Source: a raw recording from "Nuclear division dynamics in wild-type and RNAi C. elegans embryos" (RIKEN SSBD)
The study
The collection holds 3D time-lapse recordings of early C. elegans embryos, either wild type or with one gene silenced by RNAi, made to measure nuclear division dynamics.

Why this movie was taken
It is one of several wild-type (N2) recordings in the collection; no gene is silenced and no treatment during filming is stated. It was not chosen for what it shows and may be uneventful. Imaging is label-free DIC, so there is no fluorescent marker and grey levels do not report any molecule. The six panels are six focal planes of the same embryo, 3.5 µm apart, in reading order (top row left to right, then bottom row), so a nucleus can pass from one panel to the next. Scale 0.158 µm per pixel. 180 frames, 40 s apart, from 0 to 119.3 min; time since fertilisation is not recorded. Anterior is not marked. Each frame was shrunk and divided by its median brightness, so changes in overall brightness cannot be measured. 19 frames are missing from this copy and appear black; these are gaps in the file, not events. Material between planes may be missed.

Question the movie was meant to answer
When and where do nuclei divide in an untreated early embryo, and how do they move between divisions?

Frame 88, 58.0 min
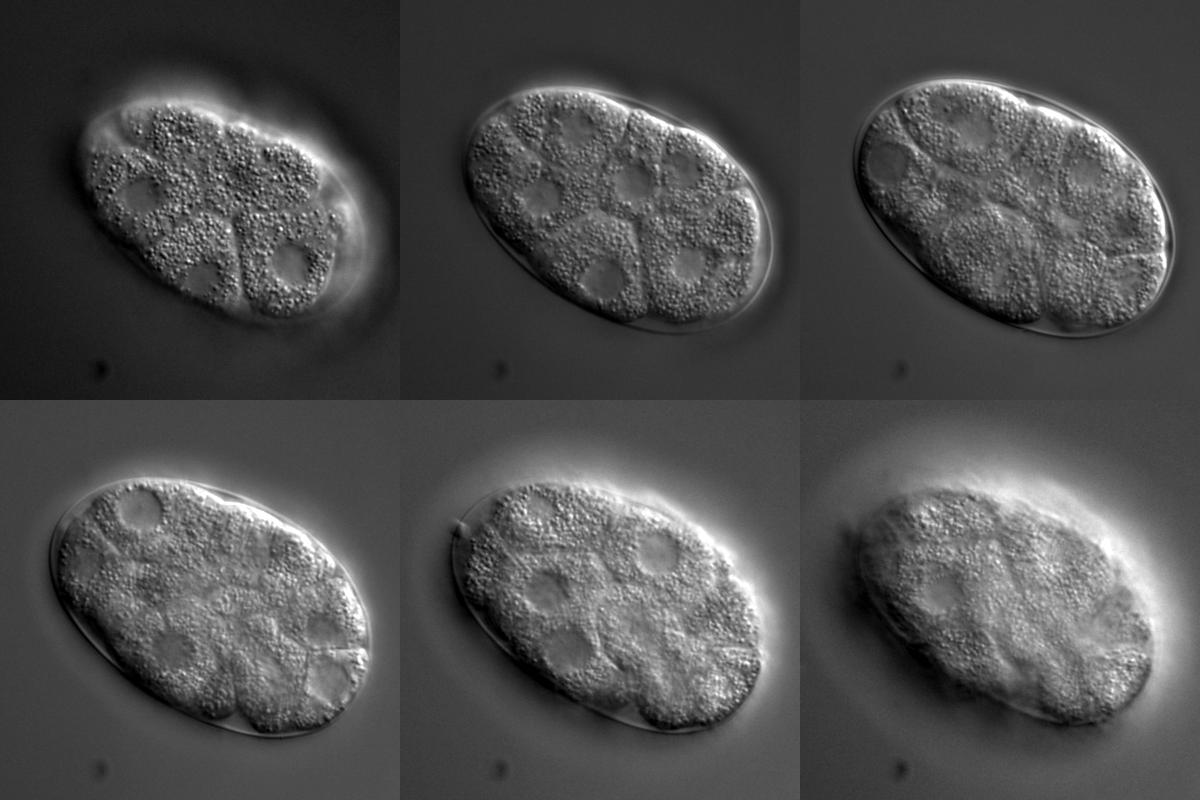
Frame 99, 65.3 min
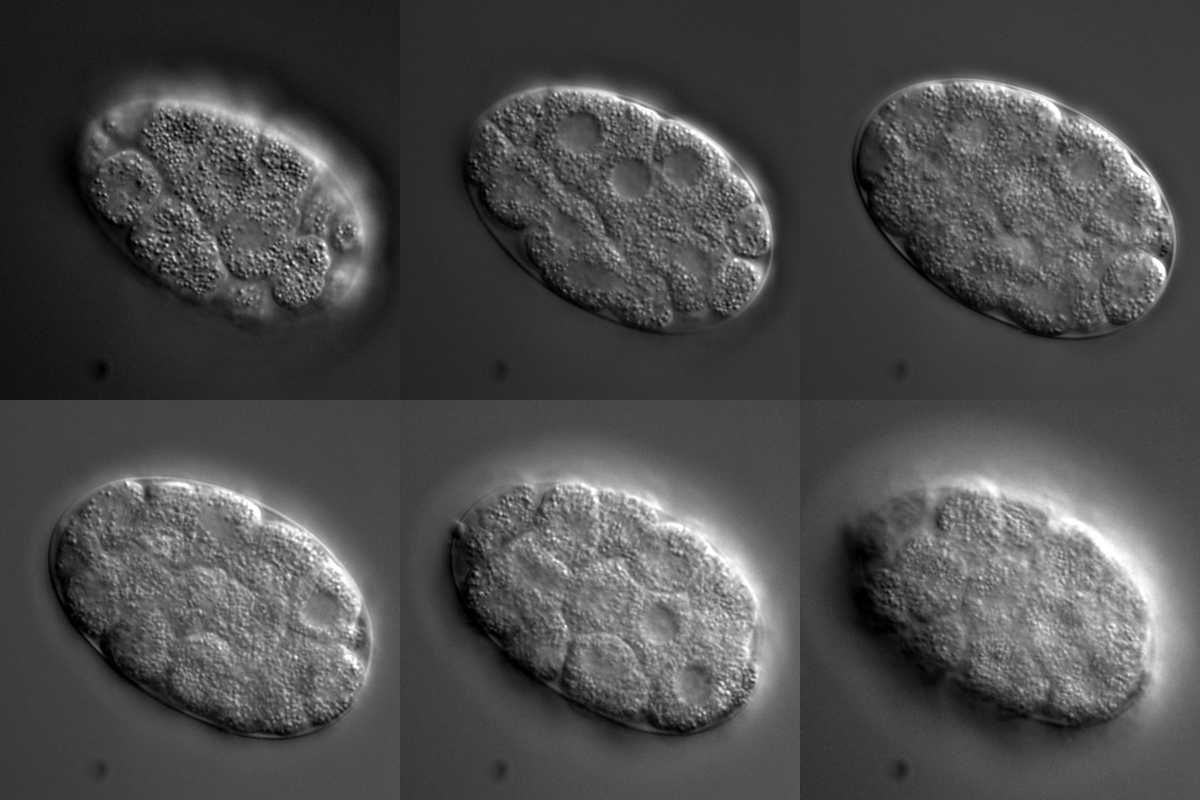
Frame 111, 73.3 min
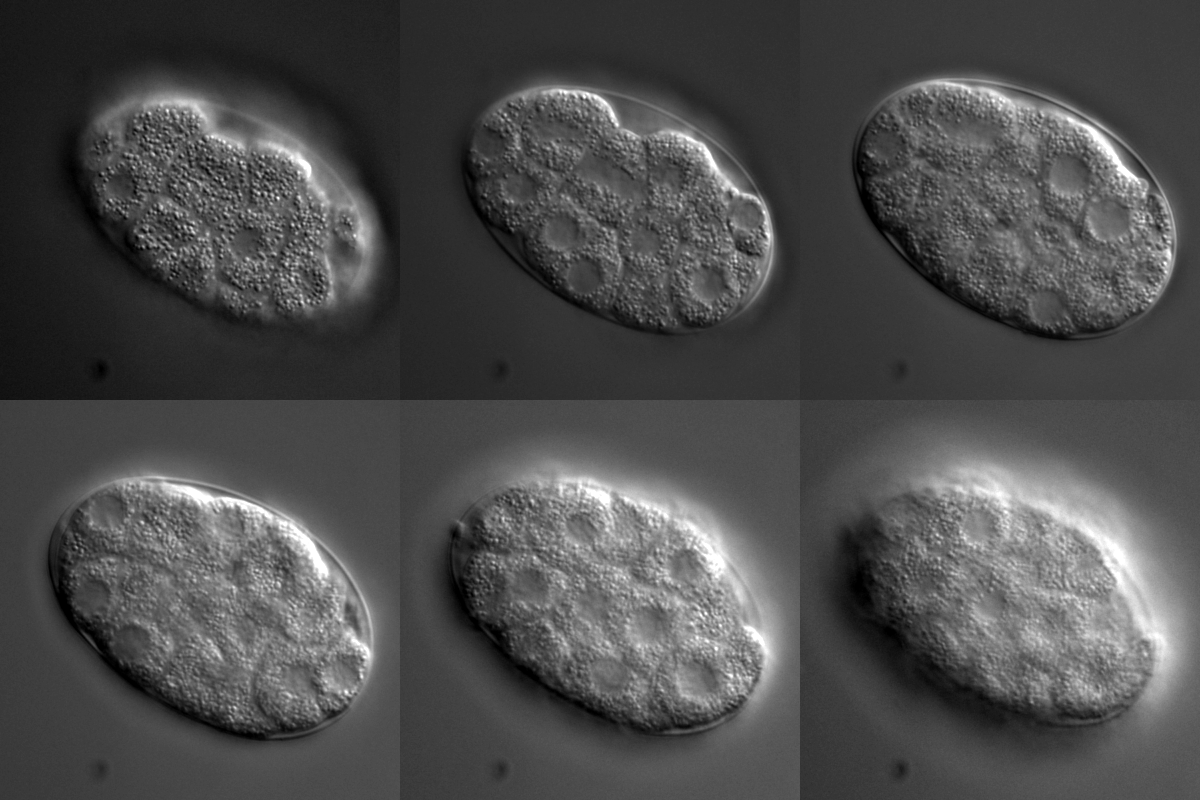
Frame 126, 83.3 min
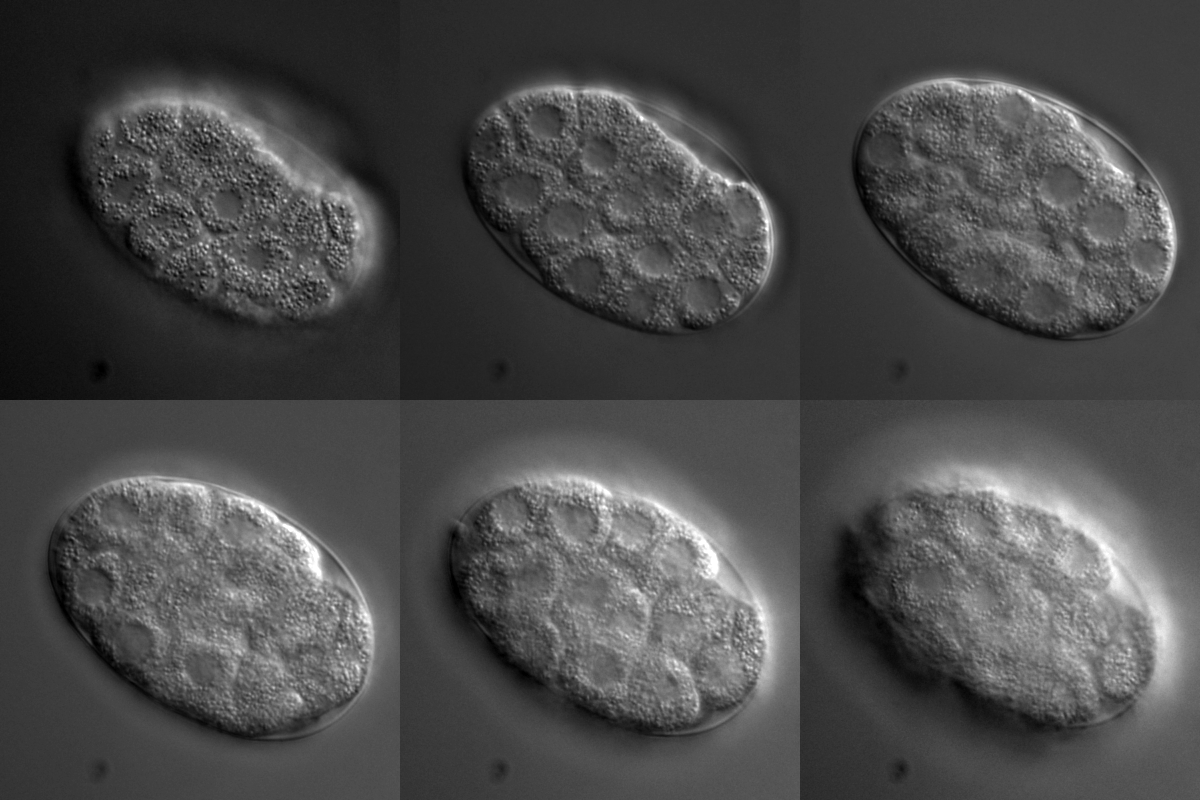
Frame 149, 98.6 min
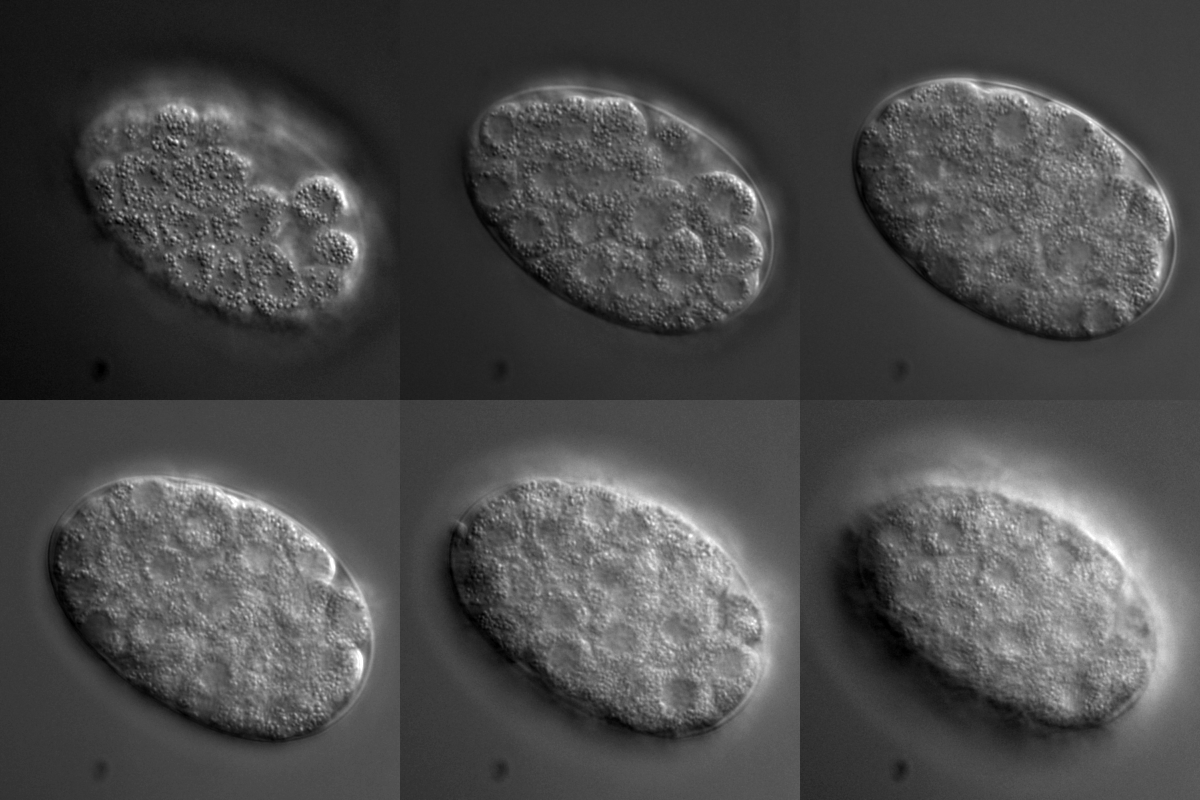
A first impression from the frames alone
The ventral depression forms in two phases, which may separate division-driven notching from true ingression. Seen: a ventral notch with the margin drawn off the shell appears at about 70.6-73.3 min, before furrows are visible in MSa and MSp. Rounded lobes follow at 74.6 min, and the surface largely flattens by 78 min. A smoother, broader concavity then forms at 83.3-84.6 min and becomes a deep cleft by 88 min. Inference: the first notch could be early apical contraction in Ea/Ep, or recoil beside MS cells rounding for mitosis. The second fits ingression better, since the probable E nuclei sink as it deepens. Established: apical actomyosin in Ea/Ep drives internalisation at about the 26-cell stage. Whether neighbour mitosis briefly interrupts or assists an already tense apical surface cannot be decided from DIC.

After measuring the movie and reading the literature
Two ventral dips lie over different cells
In 3 of 3 untreated worm embryos that could be scored, a mesoderm-precursor cell on the belly side dips before it divides and then comes back up, while the gut-precursor cells next to it sink and stay down; why the first cell dips was not tested.

What was not tested comes first: no myosin or membrane marker, no delayed MS division, no quantified nuclear depth and no boundary tracking. The cause of either dip therefore stays open.

In C. elegans the gut precursors Ea and Ep leave the ventral surface at about the 26-cell stage (established). The first reader saw a notch at 70-73 min, flattening by 78 min and a second hollow from 83 min, and asked whether these were two stages over Ea/Ep.

The dents are real. Shell and debris speck look fixed while the embryo margin withdraws, and planes 1 and 2 agree. Followed back to the MS division, the cell under the first notch is MSp, between MSa and Ea. In 3 of 3 scorable untreated embryos the notch over the presumed MSp is visible while its nucleus is still intact, and refills after division; a fourth embryo could not be scored. In the main movie it reaches about 5-7 um, read by eye.

Over Ea the margin starts leaving the shell at about frames 100-108 and reaches about 5 um by frame 132; at 78 min it is still about 3 um down. It does not return to the shell while exposed, measured in two embryos and seen by eye in a third. But the descent is stepwise. In main it stalls at frames 116-120, with a 0.1-0.4 um reversal at all four angles, exactly when the reader reported flattening. In the second embryo it is nearly flat across MS division. Read error was not measured, so a brief stall linked to neighbour division remains possible. A gap at the posterior border also closes around frames 121-125, so refilling is not confined to MSp.

The best account is two adjacent events, ordinary Ea/Ep ingression and a transient MSp deformation, perhaps mechanically coupled. MSp could be pulled, squeezed or self-contracting; simple mitotic rounding starts too late to explain the onset.

Could the presentation make this? There is no projection or averaging over time. Brightness normalisation does not move an edge. However, six planes 3.5 um apart give one flank profile, and kymographs sample fixed positions through which cells move, so late Ea readings may include covering neighbours. Averaging 5 degrees blurs depth slightly.

The record has no paper. The nearest paper opened, PMC3583717, shows Ea/Ep contraction phases, division-dependent re-exposure, and a surface cell, ABplapp, whose contraction dissolves before division. PMC10081768 times Ea/Ep contraction from MS division. What is left is MSp's pre-mitotic dip relative to the shell, which I did not find in the passages read.

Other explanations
A. One Ea/Ep ingression fully interrupted, surface returning to the shell: 0.05. Against: Ea still about 3 um down at 78 min in main.
A2. One ingression briefly stalled by MS division, plus a separate MSp dip: 0.3, compatible with the main explanation. For: 116-120 stall (main), 100-112 plateau (other4). Against: 0.1-0.4 um is 1-2.5 pixels, error not measured, stalls fall at different times relative to MS division.
Cause of MSp dip (alternatives, none tested): B. mitotic rounding alone, 0.2; against, it starts with nuclei intact in 3 of 3. C. Drawn in by Ea or squeezed by rounding neighbours, 0.45; for, contact and same minutes; against, MSp goes deeper (5-7 um) than Ea (1-2 um). D. MSp's own transient contraction, 0.2; precedent in ABplapp, no myosin seen here.
E. Drift, focus or display artefact: <0.03; shell line and speck look fixed, planes 1-2 agree and plane 3 weakly.

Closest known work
Nearest: PMC3583717 (opened). Ea/Ep contract apically, in two NMY-2 phases, while three MS cells extend over them; AB divisions retract extensions and re-expose endoderm; ABplapp contracts weakly, is partly covered, and recovers before dividing, staying on the surface. Same: transient surface changes reset around division, neighbour division altering cover. Differs: fluorescence, ectodermal example. Left as possibly new: the MSp dip before MSp mitosis, measured against the shell.
PMC10081768 (opened): times Ea/Ep contraction from MSa/MSp furrowing or MSxx birth, uncoupled early and coupled late. Same: slow-then-faster ingression. Differs: en face and starts at about MS division; here the margin moves earlier.
PMC12236823 (opened): early embryo tensions; the passages found do not address this event.
PMC8484649 (abstract opening only): MS softer and E stiffer and rounder, compatible with MSp deforming more.

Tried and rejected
Texture segmentation caught the shell in plane 2. Margin traces: first not usable, second followed the shell, one crashed, third under-read visible notches and the MS-furrow control; its low numbers, which taken alone would deny or shrink the notches, are not used. Ea/Ep nuclear tracker merged both nuclei, so the reader's 'E nuclei sink' rests on by-eye views and is not quantified. other4 rim readings after frame 128 jump (0.8-5.4 um) and are discarded as neighbours cover Ea. Withdrawn from my first draft: that Ea does not pause, that reversals are within read error, and that only MSp refills.

